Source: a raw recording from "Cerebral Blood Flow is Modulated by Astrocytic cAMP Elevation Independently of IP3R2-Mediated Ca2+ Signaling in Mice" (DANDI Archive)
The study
The authors ask whether raising cAMP in mouse cortical astrocytes changes blood vessel diameter, and whether this needs calcium release through the IP3 receptor type 2 (IP3R2). bPAC, a bacterial enzyme that makes cAMP under blue light, was expressed in astrocytes by AAV.

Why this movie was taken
It is one of many recordings comparing IP3R2 wild-type and knockout mice given the same light pulse. This is an awake wild-type male, 18 weeks old. Somatosensory cortex is seen from above with a one-photon macroscope. Astrocytes carry Pink Flamindo, a cAMP sensor that brightens as cAMP rises; vessels are dark and single cells are not resolved. Left: fluorescence, fixed contrast. Right: smoothed change from the first 18 s (mid-grey none, white brighter, black dimmer; -12% to +12%). Blue light is on from 18.9 to 19.9 s; an even flash then is light leaking into the camera. The clip is an excerpt, 0 to 119.2 s, 150 frames about 0.8 s apart, each averaging 4 raw frames. Blood volume, movement and bleaching also alter brightness; motion and bleaching are uncorrected. Scale not recorded; the picture may be rotated or mirrored.

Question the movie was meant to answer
Does the astrocyte cAMP signal change after the blue-light pulse in a wild-type mouse, and if so when, where and in which direction?

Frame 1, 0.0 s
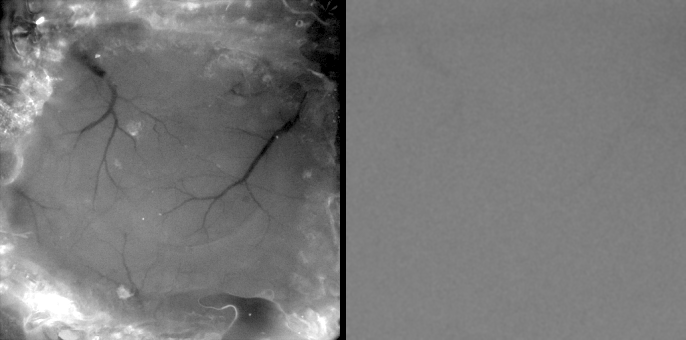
Astrocytes tile this patch of awake mouse somatosensory cortex, too fine to resolve here, and their pooled Pink Flamindo fluorescence forms the fairly even glow between the vessels. Branching surface vessels cut through it as dark trees because haemoglobin absorbs the light; the frame alone does not say which are arteries and which are veins. The very bright, irregular rim is probably tissue and bone at the window edge rather than sensor signal.

From other work, astrocytes wrap vessels with endfeet, make cAMP when noradrenaline and other transmitters activate Gs-coupled receptors, and break it down with phosphodiesterases. bPAC bypasses those receptors: blue light should make the enzyme convert ATP to cAMP inside astrocytes, and Pink Flamindo should brighten as it binds the product. The wider question is whether this cAMP alters vessel diameter and needs calcium release through IP3R2, which is intact in this animal.

For now the cortex is at rest, 19 s before the pulse. The change map is nearly uniform mid-grey, so astrocyte cAMP sits close to its baseline average, with no local hot spot. A barely darker trace near the upper-left vessel tree probably reflects slight differences in blood volume or brain position, not cAMP.

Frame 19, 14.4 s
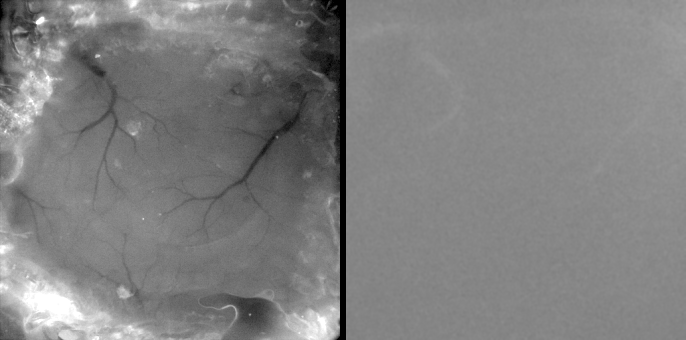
The cortex makes a small spontaneous change before any blue light arrives, probably because the awake mouse moves. Through 9.6 s the map stays near baseline. From 11.2 s the upper-left vessel tree and the right-hand trunk turn into bright lines, strongest at 12.8 to 13.6 s, when they exceed the adjacent tissue by nearly 1%. The upper-right edge lifts by 2 to 3% with them. By 14.4 s the vessel lines have partly faded, while a diffuse lift of about 1% remains.

A fleck on the rim leaves a paired light and dark mark at 11.2 and 12.8 s, so the field shifts slightly just as the vessels brighten. Movement alone could brighten them, but they may also hold less haemoglobin: in other awake mice, large draining veins briefly lose blood at the onset of running, before pial vessels fill (PMC11931294). bPAC cannot be the cause, since its light is still off. Arousal could release noradrenaline, but brief release does not detectably raise cortical astrocyte cAMP (PMC6981284), and the diffuse lift is too small to tell from haemodynamics. Fluctuations of this size are the background against which any light response must be judged.

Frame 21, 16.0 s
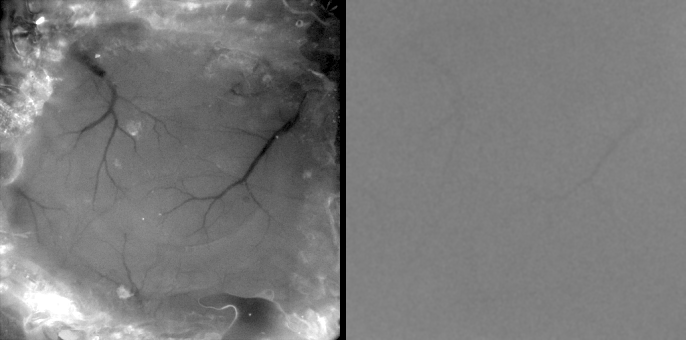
The surface vessels swing the other way, still about 3 s before the blue light. The right-hand trunk with its lower branch, and more faintly the upper-left tree, go from slightly bright to slightly dark lines. The diffuse lift of the tissue between them is mostly gone by 15.2 s, leaving the map close to baseline.

More haemoglobin along these vessels, as when they refill or widen a little, would absorb more light and darken them, though the brain settling back after its small shift could do the same. The swing from brightest to darkest takes about 2.5 to 3 s. Refilling after a movement would suit that, and so would vasomotion, reported at 0.05 to 0.25 Hz in awake mouse cortex (PMC12361817), but one swing does not establish a rhythm.

The lift's loss within about a second weakens the idea that it was astrocyte cAMP, which phosphodiesterases would probably clear more slowly. Astrocyte cAMP therefore shows no convincing change before stimulation.

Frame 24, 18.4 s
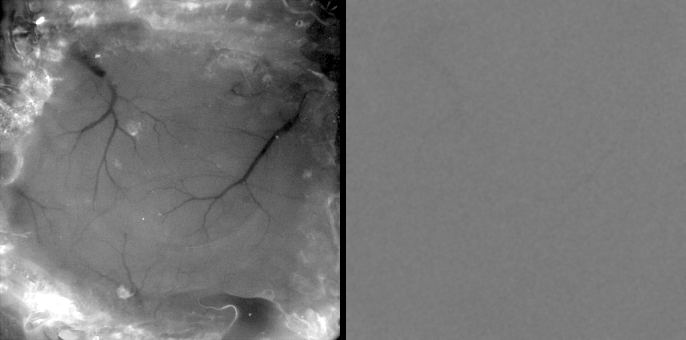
The cortex settles back to rest just before the blue light, and nothing here looks like astrocyte signalling. The dark vessel lines persist to 16.8 s and are almost gone by 17.6 s, with only a trace along the upper-left tree and right-hand trunk at 18.4 s. Blood volume along these vessels has therefore probably returned close to its average, or the brain has moved back into place. Such a quick return does not extend the earlier swings into a clear rhythm.

The tissue between the vessels is slightly and evenly darker at 18.4 s, by well under 1% or so. That is no larger than the earlier wandering and could come from blood volume or bleaching, so it is not evidence of falling cAMP. No light-leak flash is visible yet. Astrocytes thus enter the pulse with Pink Flamindo flat and near baseline, with no rising trend that could later be mistaken for a bPAC response.

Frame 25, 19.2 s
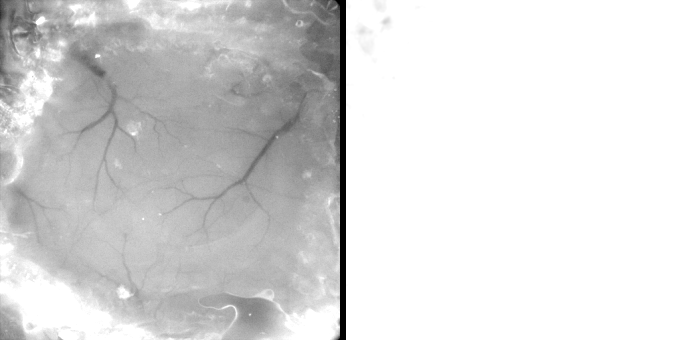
Astrocytes are now receiving the blue light, so bPAC should be switching on and starting to convert ATP to cAMP, but this frame cannot show it. The whole field brightens within one 0.8 s step and saturates the change map. The jump includes the blood-filled vessels and the rim, where astrocyte Pink Flamindo should contribute little. That pattern fits stimulation light leaking into the camera, which hides any sensor change beneath it.

The vessels look paler because leaked light is added over them, not because they have lost blood. Their branches keep the same course and roughly the same width, so no clear constriction or dilation accompanies light onset.

In other work, bPAC activates well within a second and stays active for some seconds to tens of seconds in the dark. Astrocyte cAMP could therefore keep building after the pulse, and the first useful test is whether brightness stays above baseline once the leak ends.

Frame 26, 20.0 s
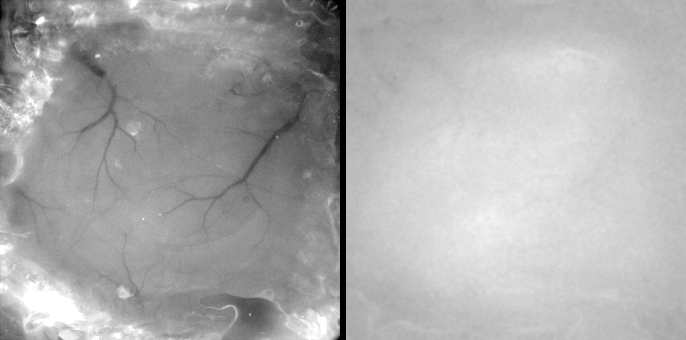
The blue light is just ending, and most of the flash has gone with it, but the cortex has not returned to baseline. A broad glow remains, roughly 8 to 9.5% above baseline over the central and lower-central tissue and about 4 to 7% toward the edges. This could be the first sign of astrocytes making cAMP, since bPAC should stay active after the pulse and would act most where the light was strongest.

The timing still prevents a firm reading. This averaged frame may include the last of the pulse, and the lift extends onto the rim, where leaked light is likelier than sensor signal. Pink Flamindo is built from the red protein mApple (PMC5544736), and some other mApple-based sensors brighten briefly in blue light without their ligand (PMC4846379). In cultured cells, however, blue light alone changed Pink Flamindo little (PMC5544736), so photoswitching is possible here but not the leading explanation.

The vessel trees barely show in the map and look unchanged in width, so a clear blood-volume change is not evident. Leftover leak or photoswitching should fade over the coming frames, whereas accumulating cAMP should hold or grow.

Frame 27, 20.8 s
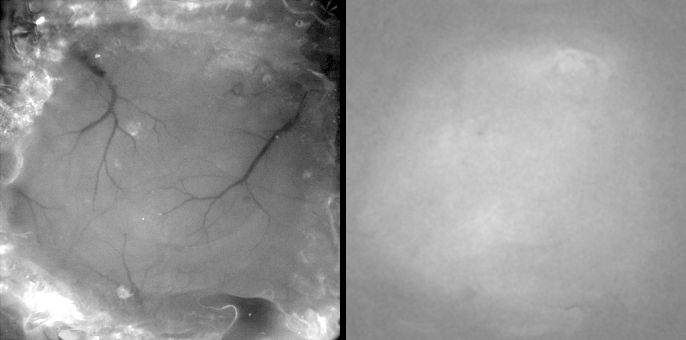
Astrocytes in the exposed cortex now hold a clearer Pink Flamindo increase about 1 s after the blue light went off, so bPAC-made cAMP becomes a more plausible cause, though not a proven one. Brightness falls by about 2% in the centre but by 3 to 4% along the right side and lower edge within this step, which fits the last of the pulse dropping out of the average. What remains is about 6 to 7% above baseline in the central and left-central tissue, with a small bright patch at the upper margin, fading to about 3% at the sides and 1% in the corners.

That retreat onto the tissue is what a sensor signal should do and leaked light should not. The smaller drop in the centre could mean that a rising sensor signal already offsets the lost leak there. Stronger light or denser AAV expression in the middle would probably explain the gradient. Photoswitched sensor would follow the same pattern, however, so only persistence or growth can separate the two. The vessel trees stay nearly absent from the map and show no clear width change, giving no sign yet of a vascular response.

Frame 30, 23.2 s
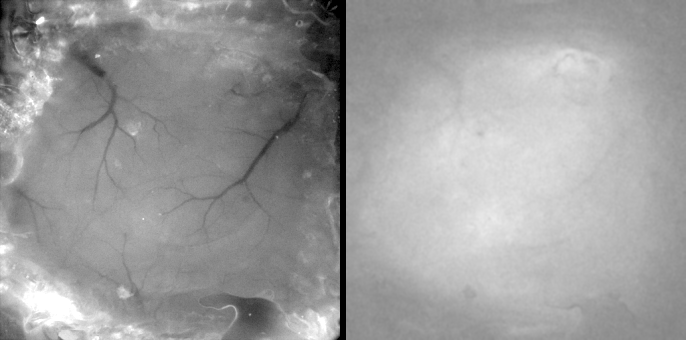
Astrocytes across the exposed cortex are now probably accumulating cAMP, because Pink Flamindo keeps brightening in the dark. From 20.8 to 23.2 s the central tissue climbs from about 6 to 7% to roughly 7 to 8.5% above baseline, strongest in the lower centre, while the margins gain 1% or less. Leaked light cannot grow after the pulse, and simple photoswitching should fade, so this favours bPAC remaining active and outpacing phosphodiesterases. The rise is broad rather than a wave spreading from one point, as expected if astrocytes were all lit together.

The upper-left vessel tree and right-hand trunk appear as faint dark lines in the map, most at 21.6 and 22.4 s, but they are not darker than before the light: they too sit 4 to 6% above baseline, less than the tissue beside them. Blood-filled vessels should carry less of the astrocyte signal, so a rising glow would leave them as dark lines without any vascular change. A brief dip of under 1% along them at 21.6 to 22.4 s could still be slight filling or movement. Their width does not change measurably.

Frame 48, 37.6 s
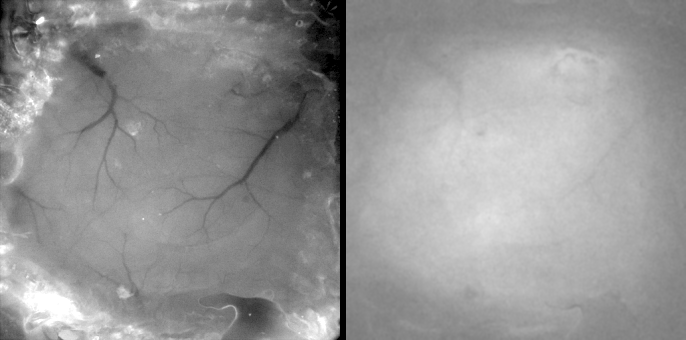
Astrocytes across the exposed cortex reach their highest cAMP signal in this interval and then begin to lose it. Pink Flamindo keeps creeping up to about 9% above baseline in the central tissue at 28 to 29 s, some 9 s after the light went off, then eases to about 7.5% by 37.6 s. bPAC-made cAMP probably still outpaces phosphodiesterases until the peak, and the two are close to balance around it. In neurons, currents driven by bPAC-made cAMP peak in about a second and halve in 10 s (PMC8522238), so this bulk astrocyte signal is slower. Nearly 18 s of persistence makes leaked light or brief photoswitching poor explanations, although slowly reversing photoswitching is not excluded.

The broad, centre-weighted pattern barely changes, so no wave of signalling is seen to spread beyond it. The margins lose about 1% after the peak as well, so much of the early easing is shared and may be bleaching or blood volume.

The upper-left tree and right-hand trunk stay on average about half a percent less bright than the tissue around them, as expected while the glow is high. The lines wax and wane by a few tenths of a percent, and no sustained change in vessel width is measurable.

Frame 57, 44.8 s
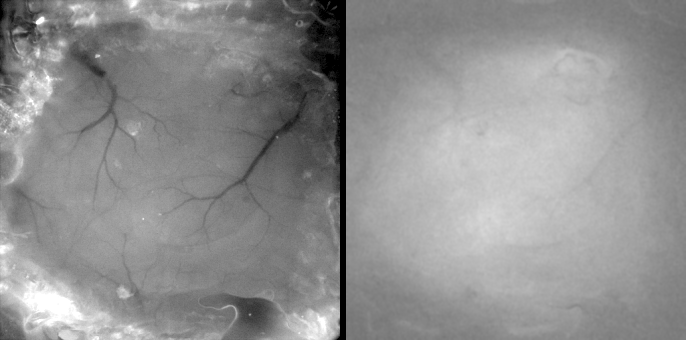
Astrocytes now appear to be clearing cAMP slightly faster than bPAC makes it. Pink Flamindo in the central tissue slips from about 7.5 to 8% above baseline at 37.6 s to roughly 6.5 to 7% at 44.8 s. The loss is gradual, with no sudden step, as expected if bPAC is returning to its dark state while phosphodiesterases keep working, though neither is measured here. The whole exposed area dims together, the lower centre stays brightest, and no edge retreats or wave crosses the tissue.

More than half of this loss is probably not clearance: the margins dim by about 0.5 to 0.6% while the centre loses 0.9%. Uncorrected bleaching or a slow rise in blood volume would do that, and slow recovery from photoswitching would look similar.

The upper-left tree and right-hand trunk remain faint dark lines throughout, about half a percent less bright than their surroundings. This is a steady offset, unlike the swing before the light, and fits vessels carrying less of the astrocyte glow. A small sustained gain in blood could add to it, but vessel widths are unchanged, so a vascular response to cAMP is still not shown.

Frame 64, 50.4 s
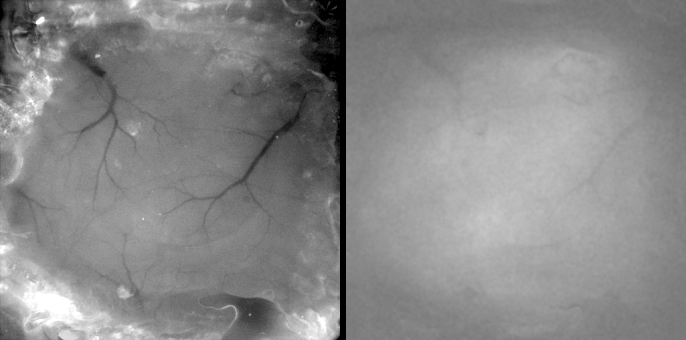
Astrocytes still hold cAMP above rest about 30 s after the pulse, but the elevation keeps draining slowly. Pink Flamindo in the lower centre goes from about 7% above baseline to 6.4% at 49.6 s, then dips to about 5.5% at 50.4 s. The centre loses somewhat more than the margins over the interval, as expected if phosphodiesterases are outpacing a waning bPAC in all the lit astrocytes.

Not all of this loss need be clearance. The last dip is shared by almost the whole field within one 0.8 s step, too fast and too even for enzymatic clearance, and parts of the upper margin then sit about 1% below baseline. Blood volume, movement or a fluctuation in light is likelier for that step, and bleaching probably adds to the slower decline.

The upper-left tree and right-hand trunk are most evident as dark lines at 45.6 to 46.4 s, nearly vanish by 48.8 s, then faintly return by 50.4 s. Such reversals over a few seconds suit spontaneous blood-volume changes or small brain shifts better than a sustained response to cAMP, and vessel widths show no measurable change.

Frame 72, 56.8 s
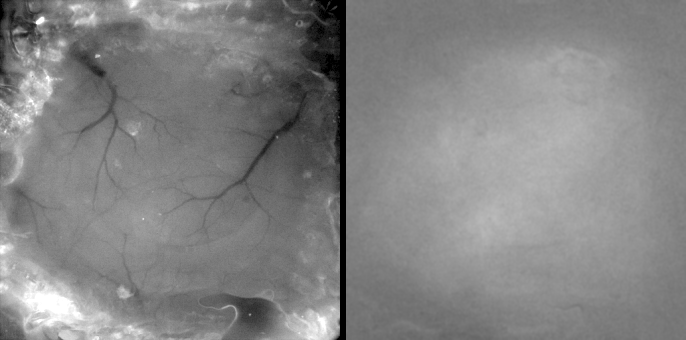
Astrocytes in the exposed cortex probably still hold extra cAMP about 37 s after the pulse, but their signal now falls faster. Pink Flamindo in the lower-central tissue recovers to about 6% above baseline at 51.2 s, then slips to roughly 4% by 56.8 s. The difference between centre and margin narrows modestly, from nearly 5% to about 4%, which is what phosphodiesterases clearing bPAC-made cAMP should do, because the centre has most to lose.

The fall is uneven, however. The lower and left margins, which responded weakly, lose about 1.5%, almost as much as the centre, while the upper margins barely change. Clearance alone would not dim the weakly responding lower edge so much, so a regional rise in blood volume or slight brain movement probably contributes, with bleaching beneath it.

The right-hand trunk is a faint dark line in the map at 50.4 and 54.4 s but has almost vanished by 56.8 s, in step with the shrinking glow around it and without a measurable width change. The fall therefore shows no matching, sustained filling of the large surface vessels, though capillary blood could still contribute.

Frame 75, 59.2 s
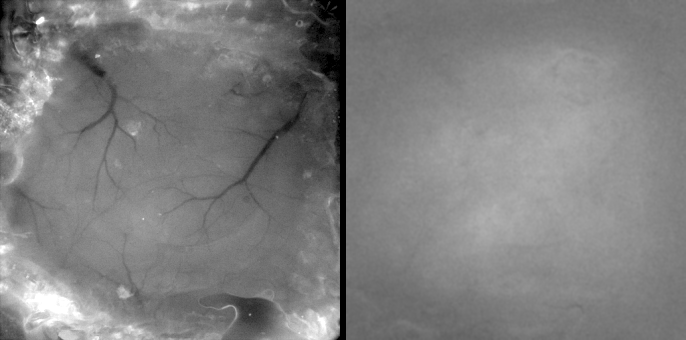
Astrocytes in the exposed cortex probably still hold extra cAMP about 39 s after the pulse, but the signal drops noticeably in these 2.4 s. Pink Flamindo loses a little under 1% throughout the central tissue: the lower centre goes from about 4.2 to 3.3% above baseline, the left-central tissue from 2.7 to 1.8%, and the patch beside the right-hand trunk, now as bright as the lower centre, from 4.4 to 3.6%.

The margins dim by 0.5 to 0.7% in the same frames, so most of this drop is shared by tissue that hardly responded to the light. A rise in capillary blood volume, slight brain movement or bleaching fits that shared part better than clearance. The remaining few tenths of a percent, lost only where astrocytes responded, could be phosphodiesterases removing cAMP, but is no larger than the earlier wandering.

The large vessel trees remain almost absent from the map and keep their width, so no resolved vascular change accompanies the falling astrocyte signal. Diameter changes too small for this view remain possible.

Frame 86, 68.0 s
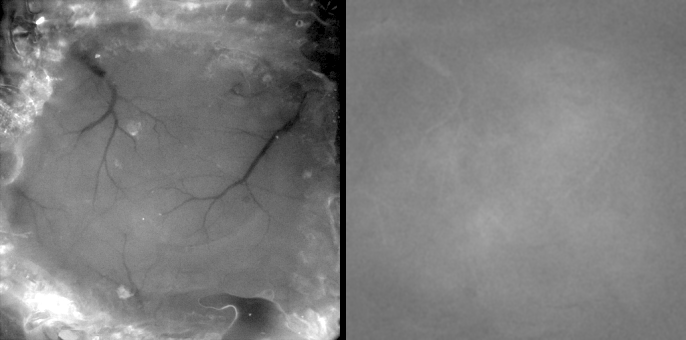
The surface vessels make another brief swing about 42 s after the pulse, probably because the mouse moves, while the astrocytes' extra cAMP signal continues to fade. The right-hand trunk and upper-left tree brighten from 60.8 s, peak at 61.6 to 63.2 s, disappear from the map by about 64.8 s, darken at 66.4 s and turn faintly bright again by 68.0 s. The rim fleck shows its paired light and dark mark at 60.8 to 63.2 s and again at 67.2 s, and the upper edge lifts, the same combination as before the light. bPAC therefore need not be the cause.

From about 64 s the branches of the upper-left tree also measure 3 to 4% wider than before, a fraction of a pixel and so at the limit of this view, while the right-hand trunk does not. In other awake mice, running empties large draining veins briefly and dilates pial arteries (PMC11931294, PMC7556878). An artery-like tree dilating after movement would fit, though vessel type is not known here.

Pink Flamindo in the lower-central tissue slips from about 3% to roughly 2% above baseline. The centre stays brighter than the margin, so some cAMP probably remains. Clearance by phosphodiesterases may contribute to the loss, but bleaching and shifting blood volume are now comparable in size to the remaining signal.

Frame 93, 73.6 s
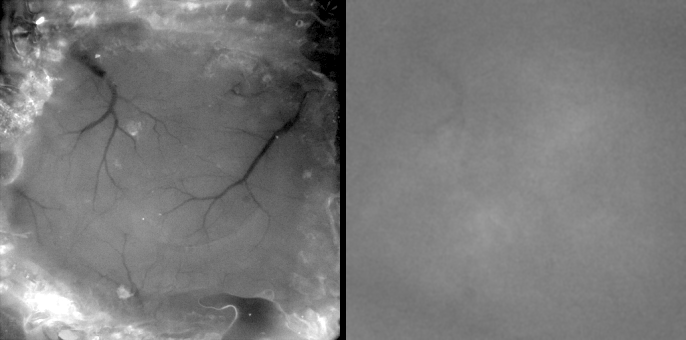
The surface vessels swing from faintly bright to dark again while the cortex as a whole dims by about 1%, so this interval is probably mostly blood volume, not astrocyte signalling. The upper-left tree and right-hand trunk lose their bright trace by 69.6 s and are dark lines at 70.4 to 72.0 s. The trunk then fades from the map, leaving a weak trace of the tree at 73.6 s. The upper-left branches stay about 3 to 4% wider than before the recent movement, at the limit of what can be measured, while the trunk keeps its width. A tree that is both darker and slightly wider suggests it is holding more blood, as after movement-linked dilation.

Pink Flamindo peaks slightly at 68.8 s, then falls to roughly 1 to 2% above baseline in the lower-central tissue and a patch beside the right-hand trunk. The margins fall too, now slightly below baseline. The surviving contrast between centre and margin suggests a little bPAC-made cAMP remains about 54 s after the pulse, although uneven bleaching could also shape it. The shared fall is therefore poor evidence of how fast phosphodiesterases clear cAMP.

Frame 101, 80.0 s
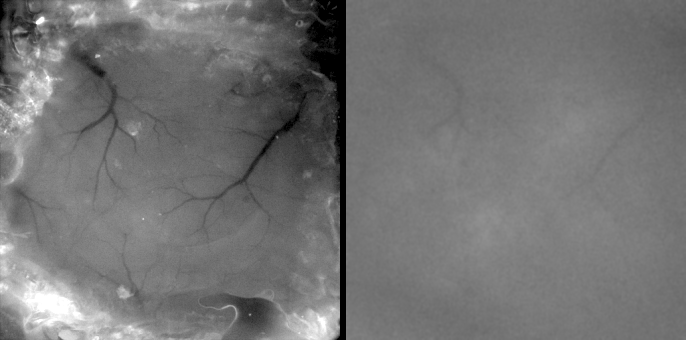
Astrocytes probably retain only a small excess of cAMP about 60 s after the pulse, and the clearer changes now come from blood and brain movement. Pink Flamindo in the lower-central tissue and the patch beside the right-hand trunk falls from about 1.4% to 0.4% above baseline, though the lower-central patch still stands about 0.6% above the tissue around it. The margins slip further below baseline, most clearly the upper-right corner at 79.2 to 80.0 s. The contrast between centre and margin narrows only slightly, so most of the dimming fits bleaching or extra blood volume better than phosphodiesterase clearance.

The right-hand trunk is faintly dark at 76.0 s, faintly bright at 77.6 s and dark again by 80.0 s, when the upper-left tree is also dark. Brief emptying and refilling could do this, but the rim fleck leaves a paired light and dark mark at 76.0 to 76.8 s, suggesting that slight movement contributes, as in the earlier swings. The intervals between swings remain irregular, which favours movement over a steady vasomotion rhythm. The upper-left branches still measure a few percent wider than before the movement at about 61 s, while the trunk shows no change.

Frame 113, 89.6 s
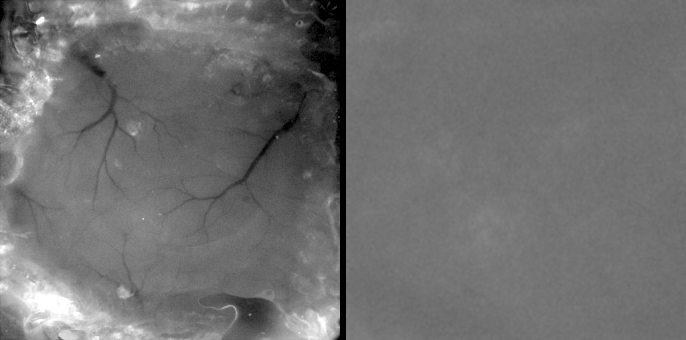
Astrocytes are probably close to resting cAMP about 70 s after the pulse, with at most a small excess left. Pink Flamindo in the lower-central tissue falls from slightly above baseline to almost 1% below it, yet this patch is still about half a percent brighter than the tissue around it; the patch beside the right-hand trunk has almost merged with its surroundings. On average the centre is no longer brighter than the margins, which also lie about 1 to 1.5% below baseline. That loss of contrast fits phosphodiesterases removing the last bPAC-made cAMP, although bleaching probably contributes to the overall fall.

The vessels make another passing swing: their dark lines are gone by about 81.6 s, the upper-left tree brightens at 86.4 s, the trunk is clearest at 88.0 s, and both vanish by 89.6 s as the cortex dims. The upper-right edge brightens with them and the rim fleck faintly shows its paired mark at 87.2 s, repeating the pattern seen before any light. That likeness favours movement, with or without a brief loss of blood, over a late bPAC effect. The slight widening of the upper-left branches has gone by about 86 s.

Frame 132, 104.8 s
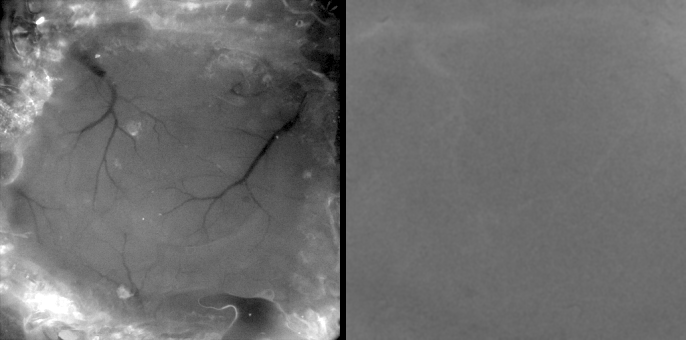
Astrocytes now show at most a trace of excess cAMP, about 85 s after the pulse. The last Pink Flamindo elevation, in the lower-central tissue, shrinks from about 0.5% above its surroundings at the start of the interval to 0.3% around 98 s and about 0.2% by 104.8 s, when it is barely visible. This steady loss of local contrast is better evidence for phosphodiesterase clearance than the overall dimming, although uneven bleaching or recovery from photoswitching could also erase it. Most of the cortex lies about 1 to 2% below baseline, which probably reflects bleaching or blood volume and does not show that cAMP has fallen below rest.

The right-hand trunk and upper-left tree are faintly dark at 92.0 s, bright at 96.8 to 97.6 s, slightly dark at 101.6 s and bright again from 102.4 to 104.8 s. The upper-right edge brightens too, and the rim fleck shows its paired mark at 104.0 s, as it did before the light. Movement of the awake mouse, perhaps with passing blood-volume changes, would fit; vessel widths stay at their earlier values.

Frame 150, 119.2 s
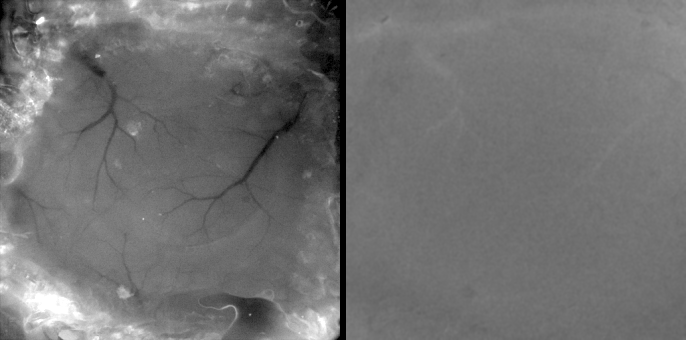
Astrocytes end the clip with no detectable cAMP excess beyond a last trace. Pink Flamindo over the central cortex wanders by less than 1%, about 1.5 to 2% below baseline, while the lower-central patch fades from about 0.2% above its surroundings to within 0.1% by about 113 s, some 93 s after the pulse. No second response is seen.

The surface vessels still fluctuate. Both trees are bright at 105.6 s, their lines vanish by 107.2 to 108.0 s, the upper-left tree is faintly dark at 109.6 s, and both are bright again by 118.4 to 119.2 s. The rim fleck shifts at 105.6 and 118.4 s and the upper-right edge brightens, as before the light, so movement remains likelier than a delayed cAMP effect.

Over the whole clip, the exposed astrocytes brightened broadly after the pulse, peaked about 9 s after the light went off at roughly 9%, fell to half in about half a minute more and lost the last trace over the next minute, consistent with bPAC-made cAMP being cleared. Photoswitching is not excluded without a bPAC-free control. The only measurable width change, 3 to 4% in the upper-left branches from about 64 to 82 s, followed movement, not the pulse. IP3R2 dependence needs the knockout.

